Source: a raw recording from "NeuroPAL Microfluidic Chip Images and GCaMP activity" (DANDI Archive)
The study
The authors image calcium across the head neurons of young adult C. elegans given two odours and a salt, and ask how activity across the identified neurons represents chemical stimuli. In a NeuroPAL strain (here OH16230), a colour code in a separate still image lets each neuron be identified.

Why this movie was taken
It is one of many such recordings, with stimulus order varying between worms; it was not chosen for what it shows and may be uneventful. The worm is semi-immobilized in a microfluidic chip. All neurons carry nuclear GCaMP6s: round spots are nuclei, brighter when calcium rises. Pulses: 2-butanone 19.8-29.8 s, 160 mM NaCl 79.8-89.8 s, 2,3-pentanedione 139.8-149.8 s. One grey panel, spinning-disk confocal, 4 volumes a second, 3 averaged per frame (0.75 s); 240 frames, 0-179.2 s, an excerpt of a longer recording. Maximum projection of 21 planes 1.5 µm apart, so nuclei can overlap. Pixels 0.267 µm; contrast fixed, gamma 0.7; motion and bleaching uncorrected. No colour code or labels are shown, so neurons cannot be named here; the view may be rotated or mirrored. Fine specks behind the brain are probably autofluorescent gut granules.

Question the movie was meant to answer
Does the brightness of any nuclei change around each chemical pulse, which ones and when, and how does this compare with changes outside the pulses?

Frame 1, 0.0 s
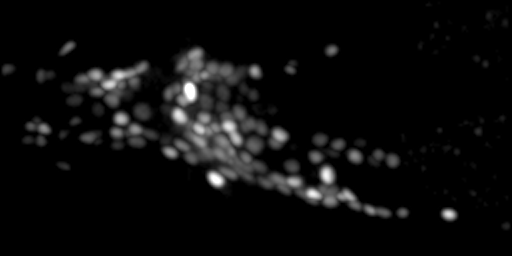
The worm's head nervous system is at rest with respect to added stimuli, about 20 s before butanone arrives. The gut granules lie behind the brain, so the nose is at the opposite end. The foremost nuclei probably belong to the anterior ganglion and anterior pharyngeal neurons. The dark gap behind them probably holds the nerve ring, a neuropil of processes that a nuclear sensor leaves unlit. The crowded cells behind the gap form the main head ganglia, and the file trailing back from them is probably the retrovesicular ganglion and start of the ventral cord, which would mark the ventral side.

In other work, amphid sensory neurons reach the nose with dendrites and detect chemicals there: AWA and AWC sense many odours, ASE senses salt. They signal through the ring to interneurons and motor neurons. Most of these cells use graded potentials, and calcium entry reaches the nucleus with a lag, so GCaMP6s reports activity smoothed over seconds.

Nuclei already differ greatly: one just behind the gap and one at the ventral edge are near saturation, while many neighbours are dim. High resting calcium or strong sensor expression could each explain this, and a single frame cannot separate them. Only change over time will reveal activity, including spontaneous activity before the first pulse.

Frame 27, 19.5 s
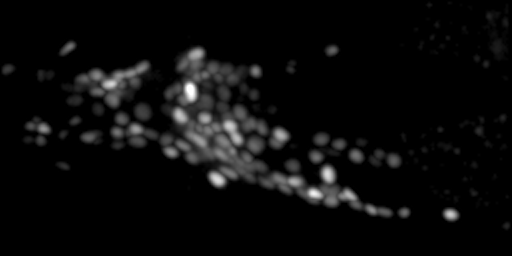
Some head neurons change their calcium before any chemical is added, so the resting brain is spontaneously active. One neuron at the front of a row of three in the middle of the main ganglion cycles: it is high at 0 s, low by about 2 s, high again at 4-5 s, low at 9-12 s, up near 16 s and low once more by 19.5 s. A small nucleus at the ganglion's front ventral edge does the opposite, peaking near 12 and 19.5 s, as antagonistic neurons would. Others change only once. A round nucleus in front of the nerve ring gap holds for about 12 s and then loses more than half its signal, while a bright one in the anterior cluster stays up until about 16 s and has dropped by 19.5 s.

Bleaching should dim neighbours together, and the head barely shifts, so these cell-specific changes probably reflect varying calcium entry against continued pumping. Ongoing network activity or residual effects of earlier handling could drive them. The ventral-edge neuron also dims, where bleaching is harder to exclude.

At about 14 s a diffuse glow rises abruptly in the gut and fades by about 20 s, possibly an intestinal calcium transient. Butanone is due 0.3 s later, so changes already under way should not be credited to it.

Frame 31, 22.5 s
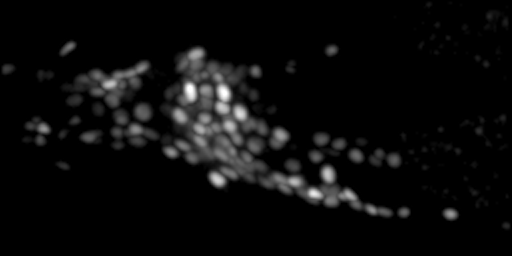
A group of neurons in the main ganglion behind the nerve ring raises its calcium together, about 1-2 s after butanone is switched on. They change little at 20.2 s, begin to rise at 21.0 s, and by 21.7 s one previously dim oval neuron in the dorsal ganglion shines strongly. By 22.5 s it is near saturation, the two cells just behind and ventral to it are bright, and several others have risen more modestly. A round nucleus in front of the ring gap joins late.

Other cells fall: the rear cell of a bright pair in the ganglion dims from 21.0 s, in step with the rises, without a head shift large enough to produce opposite changes. The front cell of the mid-ganglion row also rises while the small front ventral-edge nucleus falls, but those two were already alternating about every ten seconds, so their change may simply be the next cycle.

For the rest, the timing fits odour-evoked sensory input, probably spreading to interneurons. However, spontaneous switches of command-circuit state also activate and silence cells together in other recordings, and switching the flow could itself be felt, so one pulse cannot prove causation.

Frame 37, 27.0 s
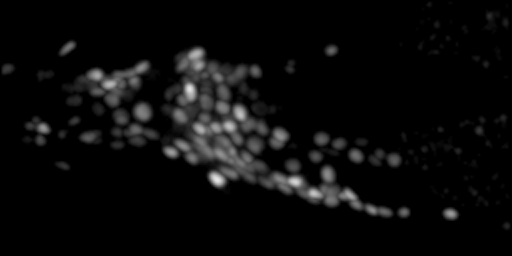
The coordinated activation breaks up into different time courses while butanone is still flowing, so these falls are not caused by odour removal. In the main ganglion, the oval neuron near saturation at 22.5 s loses most of its signal by 24.0-24.7 s. Its neighbour toward the rear peaks later, around 24 s, and declines more slowly, and an adjacent cell fades gradually. The middle cell of the mid-ganglion row keeps climbing to 27.0 s, and the round nucleus in front of the ring gap holds most of its gain. The row's front cell peaks near 24 s and weakens, and a dorsal nucleus rises from about 23 s to 27 s beside it; the two also rose together before the pulse, so this may be their own cycle.

The brief cells probably stop admitting calcium through adaptation or inhibition, with clearance and sensor unbinding shaping the decay. In other work, some odour neurons desensitize within seconds.

A second process begins here: the neuron at the front of the dorsal ganglion just behind the ring gap, bright from the start, falls by about a quarter between 22 and 27 s. The cell ventral to it and a neuron on the dorsal side of the ventral file fall by about a third. This joint loss is too fast for bleaching and suggests that an ensemble is switching off; odour may trigger it, or it may be spontaneous.

An anterior-cluster neuron rises only late in this interval, too late to be a simple onset response.

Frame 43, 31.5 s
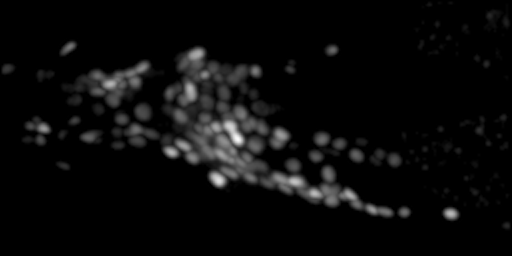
A neuron in the middle of the main ganglion switches on as butanone is withdrawn. It is the rear cell of the bright pair that dimmed at odour onset; it stays low through 29.2 s, begins to rise at 30.0 s, is clearly brighter at 30.7 s and nears saturation by 31.5 s. Its neighbour, just in front and dorsal, brightens further. A small dorsal nucleus and one at the ganglion's front edge also rise, more modestly.

Suppression during odour followed by a rise on removal fits an OFF response. In other work, odour lowers calcium in AWC and its removal lets calcium in [PMC3426523], exciting downstream interneurons. This cell could be such a sensory neuron or its target, but a single coincidence with odour removal cannot exclude spontaneous activity.

The onset responses were already fading, and the more dorsal bright cell behind the oval neuron declines steadily. The front cell of the mid-ganglion row has lost its gain by about 28.5 s, which may be its own cycle. The round neuron ahead of the ring gap falls mainly after 30 s, so its gain lasted as long as the pulse. The dorsal neuron behind the ring gap and its two partners keep losing calcium across odour removal, so that decline follows neither odour onset nor its end tightly. The anterior-cluster neuron's late rise also subsides.

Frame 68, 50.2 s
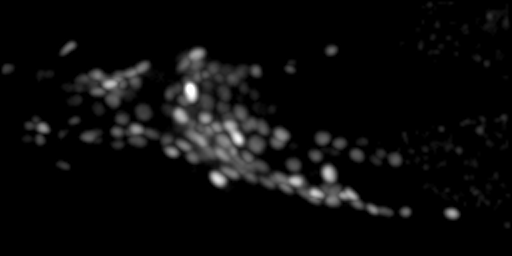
The ensemble that was bright at the start and faded from butanone onward switches back on with no chemical pulse. The neuron at the front of the dorsal ganglion, just behind the ring gap, creeps up from about 39 s, passes half of its rise by 44.2 s, about 14 s after butanone ended, and is near saturation by 47.2-50.2 s. Two cells ventral to it, a nearby elongated nucleus and the neuron on the dorsal side of the ventral file also rise, while a pair at the ganglion's front ventral edge dims.

This slow, opposed recruitment probably reflects a switch in network state. In other recordings command interneurons and motor neurons show prolonged, anticorrelated activity, although changes in bacterial stimuli can also drive them maximally only after tens of seconds [PMC13661047], so a delayed odour after-effect remains possible.

Earlier, the front cell of the mid-ganglion row is active again from 34.5 to 43 s and falls by 44.2 s, together with the dorsal nucleus that has cycled with it. The OFF candidate peaks near 33-37 s, then declines only slowly, suggesting prolonged calcium entry after odour removal.

The gut glows again from 39 s and fades by about 45 s, about 25 s after its first flare, away from any pulse.

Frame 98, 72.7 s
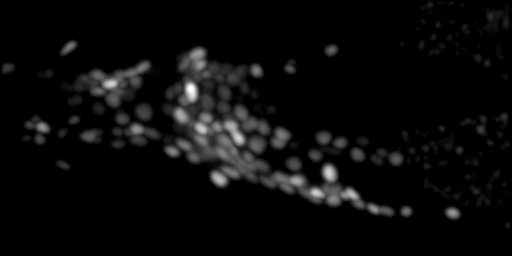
Two kinds of spontaneous activity now run side by side, with no chemical present. The slow state persists: the dorsal ganglion neuron just behind the ring gap stays near saturation for over 15 s and eases only slightly by 72.7 s. The bright cell ventral to it holds until about 65 s, then declines, so the group is leaving this state unevenly. The likely OFF candidate keeps fading slowly.

On a faster timescale, the front cell of the mid-ganglion row repeatedly gains and loses calcium: high at 54.0 and 61.5 s, low at 57.7 and 65.2-67 s, then high again at 72.7 s. The small front ventral-edge nucleus does the opposite, as these cells already did before any pulse. In other recordings head motor neurons such as SMDD and SMDV alternate on a faster timescale than the command cells [PMC13661047], though identities are unknown here and small movements among overlapping nuclei may contribute. The elongated cell beside it mainly belongs to the slow state, staying high throughout, with only a slight opposite ripple. Any salt response must exceed these fluctuations.

The gut flares a third time, from about 63 to 69 s, again about 25 s after the last. Repetition at this spacing makes a rhythmic intestinal source likely.

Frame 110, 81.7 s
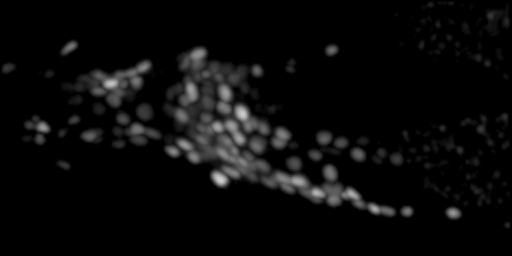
The slow spontaneous state ends before the salt arrives, and the neurons that led the butanone response then activate again about 2 s after NaCl onset. From about 75 s the dorsal neuron just behind the ring gap loses calcium steadily. The mid-ganglion neuron of the faster alternation falls by 77.2 s, and the neuron on the dorsal side of the ventral file also fades. None of these declines can be credited to salt.

At 80.2 s, 0.4 s into the pulse, little else has changed, and at 81.0 s the first slight rises appear. By 81.7 s the oval dorsal ganglion neuron and the two cells just behind and ventral to it have brightened abruptly, the rearmost most strongly; with butanone the oval cell led. A smaller neighbour rises modestly. The rear cell of the bright pair, the OFF candidate, dims in the same step, as it did at butanone onset. Opposite changes in adjacent cells argue against motion.

A repeat in the same cells at the same delay makes a stimulus-locked response much more likely than coincidence. They could be broadly tuned sensory neurons, or interneurons receiving both odour input and input from salt cells such as ASEL, which respond to salt increases in other work [PMC8045692]. Both pulses also switch the flow, so a mechanical contribution is not excluded.

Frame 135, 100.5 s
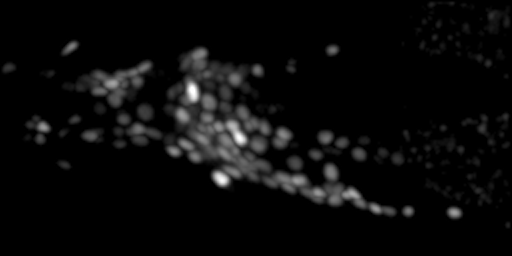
A salt-linked activation of several time courses gives way to an OFF response, then to the slow network state seen earlier. The rearmost strong responder is near saturation by 82.5 s, holds through 87.7 s and has lost most of its excess by 91.5 s, under 2 s after salt ends, so its calcium follows the pulse; butanone had driven it only briefly. The oval dorsal responder peaks at 82.5 s and is already dim at 84.7 s, and a small dorsal nucleus flashes near 84 s. A slower set, including the middle cell of the mid-ganglion row, a cell behind the rearmost responder and one in the ventral ganglion, climbs throughout the salt, peaks at about 88-90 s and declines from 90.7 s.

The bright pair is suppressed during salt. Both cells rise from 90.7 s, and the rear one is near saturation by 94.5-97.5 s. Repeating suppression and rebound with a second chemical strengthens the OFF interpretation; a broadly tuned sensory neuron or a shared target could explain it.

The dorsal neuron behind the ring gap rises gently from about 91 s and steeply from 97.5 s to near saturation by 100.5 s, the cell ventral to it lags, and the front ventral-edge pair dims. That state again follows a pulse, so a stimulus after-effect deserves more weight, though spontaneous switching remains plausible.

The gut flares from about 88 to 94 s, on its own 25 s schedule, so its overlap with the end of salt is probably chance.

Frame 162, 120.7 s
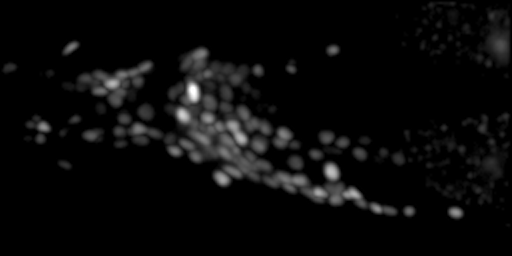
The brain settles into the slow state it held at about 44-72 s, again with no chemical present. The dorsal neuron behind the ring gap stays near saturation throughout, but its partners join late: the cell ventral to it climbs until about 107-111 s, the neuron dorsal to the ventral file brightens by 107.2 s, and a mid-ganglion neighbour gains modestly. The same cells returning together suggests a coupled ensemble, probably command-like interneurons and motor neurons held active by recurrent excitation, although a stimulus after-effect is not excluded.

The large ventral-edge neuron loses calcium mainly between 103.5 and 111 s, probably through inhibition or withdrawn excitation. The OFF candidate again decays slowly, as after butanone. The front cell of the mid-ganglion row, which alternated so regularly earlier, is active only around 108-113 s.

The gut flares a fifth time, from about 119.5 s to a peak at 120.7 s, this time some 31 s after the last. Leaky GCaMP in intestinal cells could be reporting the periodic calcium signals that drive defecation in other work, where feeding worms cycle every 45-50 s at 20 °C [PMC2409367]; the shorter interval here leaves that identification open.

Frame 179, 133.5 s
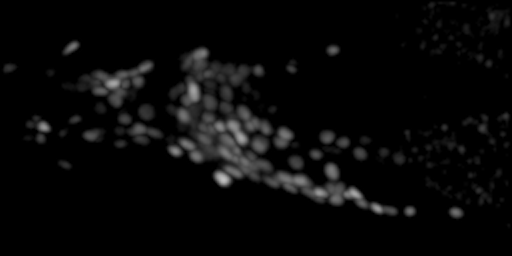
The slow network state now collapses without a stimulus, more than 6 s before pentanedione is due. The cell ventral to the dorsal ganglion neuron fades first, from about 120-123 s. The dorsal neuron itself holds most of its signal until about 125 s, then falls clearly from 127.5 s to 133.5 s. The neuron dorsal to the ventral file weakens over the same seconds, while the front ventral-edge pair and the large ventral-edge neuron regain calcium. These opposite changes argue against bleaching and suggest mutual inhibition, or a shared switch, between two ensembles. Both complete episodes of this state lasted roughly 30 s and began after a pulse, but the state was also on at the start of the excerpt, before any pulse in it, which favours intrinsic dynamics over a stimulus after-effect without settling the matter.

The front cell of the mid-ganglion row fires a separate transient, rising by 123 s, peaking around 125-127.5 s and gone by 131.2 s, together with the dorsal nucleus that has cycled with it throughout, so the faster alternation continues in slower form.

The gut signal fades by about 125 s. Such brief repeated rises, each lasting about 5 s, fit intestinal calcium transients.

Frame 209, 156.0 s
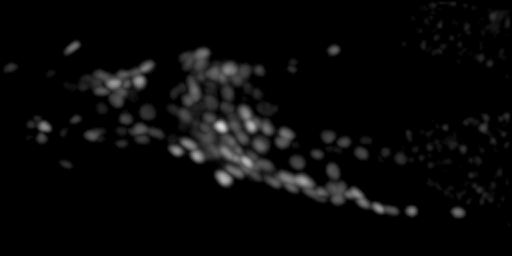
Pentanedione evokes a response as prompt as those to butanone and salt, on a background left quiet by the collapsed slow state. At 141.0 s the oval dorsal ganglion neuron has barely stirred; by 141.7 s it is bright and by 142.5 s near saturation, the same delay at which it rose with both earlier chemicals. It has lost about a third of this by 144.7 s and half by 148.5 s, suggesting adaptation or inhibition, and reaches baseline only after odour removal. An elongated mid-ganglion neuron peaks near 143 s. The round neuron ahead of the ring gap peaks at 144-146 s, as with butanone but not salt. The rearmost cell that answered butanone and salt does not respond at onset, so tuning differs among neighbours and flow alone cannot explain the pattern. Two small nuclei near the front of the head switch on at 142.5 s and off by 151.5 s, closely matching this odour alone.

The OFF candidate halves during the pulse but shows no rebound by 156.0 s. The slow state was low at all three removals, so the chemical itself is the likelier reason, though other state differences remain possible.

After removal, a small dorsal nucleus flashes at about 152 s, the rearmost cell rises weakly to 156 s, and two cells behind a mid-ganglion neuron climb with it; that neuron was already rising before the pulse, so this set may be network-driven.

The gut flares at 145-151 s, about 25 s after the last.

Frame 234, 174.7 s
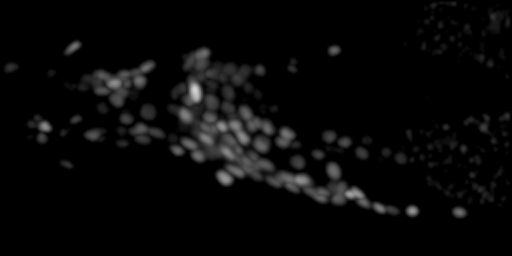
The slow network state switches on again, without any chemical, about 21-25 s after pentanedione ended. The handover has an order. The middle cell of the mid-ganglion row, near saturation for over ten seconds, declines from about 167 s and has lost much of its calcium by 171.7 s, while the front ventral-edge pair begins to dim. The dorsal neuron behind the ring gap turns upward at about 171 s and has covered roughly two thirds of its climb by 174.7 s; the cell ventral to it follows from about 173 s and the neuron dorsal to the ventral file from about 174 s. Release from inhibition by the fading ensemble is one explanation; a shared upstream switch is another.

Timed to half-rise, the three onsets came roughly 14, 8 and 24 s after their pulses, which favours intrinsic switching over a fixed after-effect.

Earlier, a round neuron at the rear of the anterior cluster peaks near 161 s and a rear ventral-file neuron, probably a motor neuron, jumps at 158-160 s; both then decline, probably spontaneously. The odour-responsive round neuron closer to the ring gap stays dim. The OFF candidate shows no prompt rebound, but it and its front neighbour recover slowly from about 165-168 s, more than 15 s after odour removal and alongside the changing network state, so this is not an OFF response.

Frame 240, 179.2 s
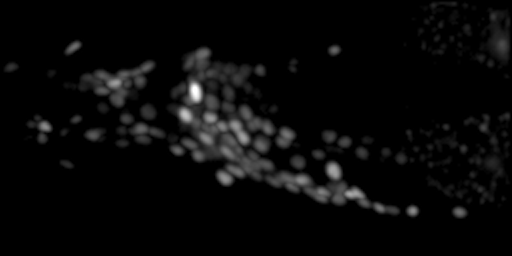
The same slow ensemble is still being recruited as the excerpt ends, with no chemical present, about 25-29 s after pentanedione ended. The dorsal neuron behind the ring gap is near saturation by about 177 s, while the cell ventral to it, a mid-ganglion neighbour and the neuron dorsal to the ventral file keep climbing to 178.5-179.2 s. A small mid-ganglion neuron loses calcium as they rise, and the front ventral-edge pair stays subdued. The return of the same members, with the dorsal cell leading, supports a coupled network state, probably command-like, and slower partners may integrate its input. The OFF candidate keeps recovering alongside them. Such changes rival the pulse responses in size, so size alone cannot identify a stimulus response; delay and repetition across pulses are better guides.

The gut flares a seventh time from about 177 s, more strongly on the dorsal side, about 32 s after the sixth. Seven events 25-32 s apart support an intestinal calcium rhythm that ignores the pulses, although the defecation cycle in feeding worms is slower, about 45-50 s [PMC2409367]. That cycle also shifts with temperature, food and mechanical stimulation, so confinement in the chip may matter.

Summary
The worm's head neurons combine responses to chemicals with strong ongoing network activity, and nuclear GCaMP6s reports both, smoothed over seconds. A recurring slow state involves a dorsal neuron just behind the nerve ring gap, the cell ventral to it and a neuron dorsal to the ventral file. All three are bright at 0.0 s, fade from about 22 to 34 s, and are active again at about 44-77, 98-130 and from 174 s to the end. A front ventral-edge pair tends to do the opposite, so mutual inhibition or a shared switch is plausible. A faster alternation between a mid-ganglion neuron and a small front ventral-edge nucleus runs from the start and through butanone.

Onto this background, all three chemicals (butanone 19.8-29.8 s, salt 79.8-89.8 s, pentanedione 139.8-149.8 s) evoke a prompt response: an oval dorsal ganglion neuron rises 1-2 s after each onset. Other cells respond to one or two chemicals, briefly or for the whole pulse. Sensory input probably spreads to interneurons, where adaptation or inhibition shapes its duration. A general decline, partly bleaching, runs throughout.

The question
Largely answered, without names. Nuclei change around each pulse, and some changes repeat. The oval dorsal neuron brightens between 21.0 and 21.7, 81.0 and 81.7, and 141.0 and 141.7 s, and stays near baseline outside the pulses. The cell behind it rises briefly with butanone, stays high through salt and does not answer pentanedione onset. The round neuron ahead of the ring gap rises with both odours but not salt. Two small nuclei near the front of the head are on only at 142.5-151 s, with pentanedione. A slower mid-ganglion set ramps up through salt, but also rises around 150-168 s without it. An OFF candidate dims at all three onsets and rebounds at 30.0-31.5 and 90.7-97.5 s, but not after pentanedione. Changes outside pulses are equally large (44-50, 97-100, 172-179 s), so size does not separate evoked from spontaneous activity; the fixed delay and repetition do. Flow switching accompanies every pulse, so a mechanical part in the shared response is not excluded, and selectivity rests on one trial per chemical.

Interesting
1. The same slow ensemble is active at 0.0 s, before any pulse in this excerpt, and returns three times at unequal delays after pulses (half-rise about 14, 8 and 24 s). Other worms recorded in the same way also switch such states between pulses. This favours an intrinsic, perhaps command-like, state, although in other work command and motor neurons can respond maximally tens of seconds after a bacterial stimulus changes [PMC13661047]. I am fairly sure of the recurrence, less of its cause. Test: identify the cells with NeuroPAL, record without stimuli, and silence the dorsal neuron.

2. The oval neuron answers all three chemicals with the same delay, while the OFF candidate dims with all three but rebounds only after butanone and salt. The slow state was low at all three removals, so the missing rebound more likely depends on the chemical. Confidence is high for the timing, low for the cause. Test: repeat pulses in shuffled order, include buffer-to-buffer switches to expose flow responses, and compare *unc-13* mutants, where reduced synaptic transmission would help separate sensory from network effects.

3. Gut signal flares seven times, peaking near 15, 40, 64, 89, 121, 146 and 178 s, independently of the pulses. This suggests a rhythmic intestinal calcium signal with a 25-32 s interval, faster than the 45-50 s defecation cycle of feeding worms at 20 °C [PMC2409367]. Confidence is high for the rhythm, moderate for its source. Test: longer recordings covering the gut, with muscle contractions scored and *itr-1* mutants compared.

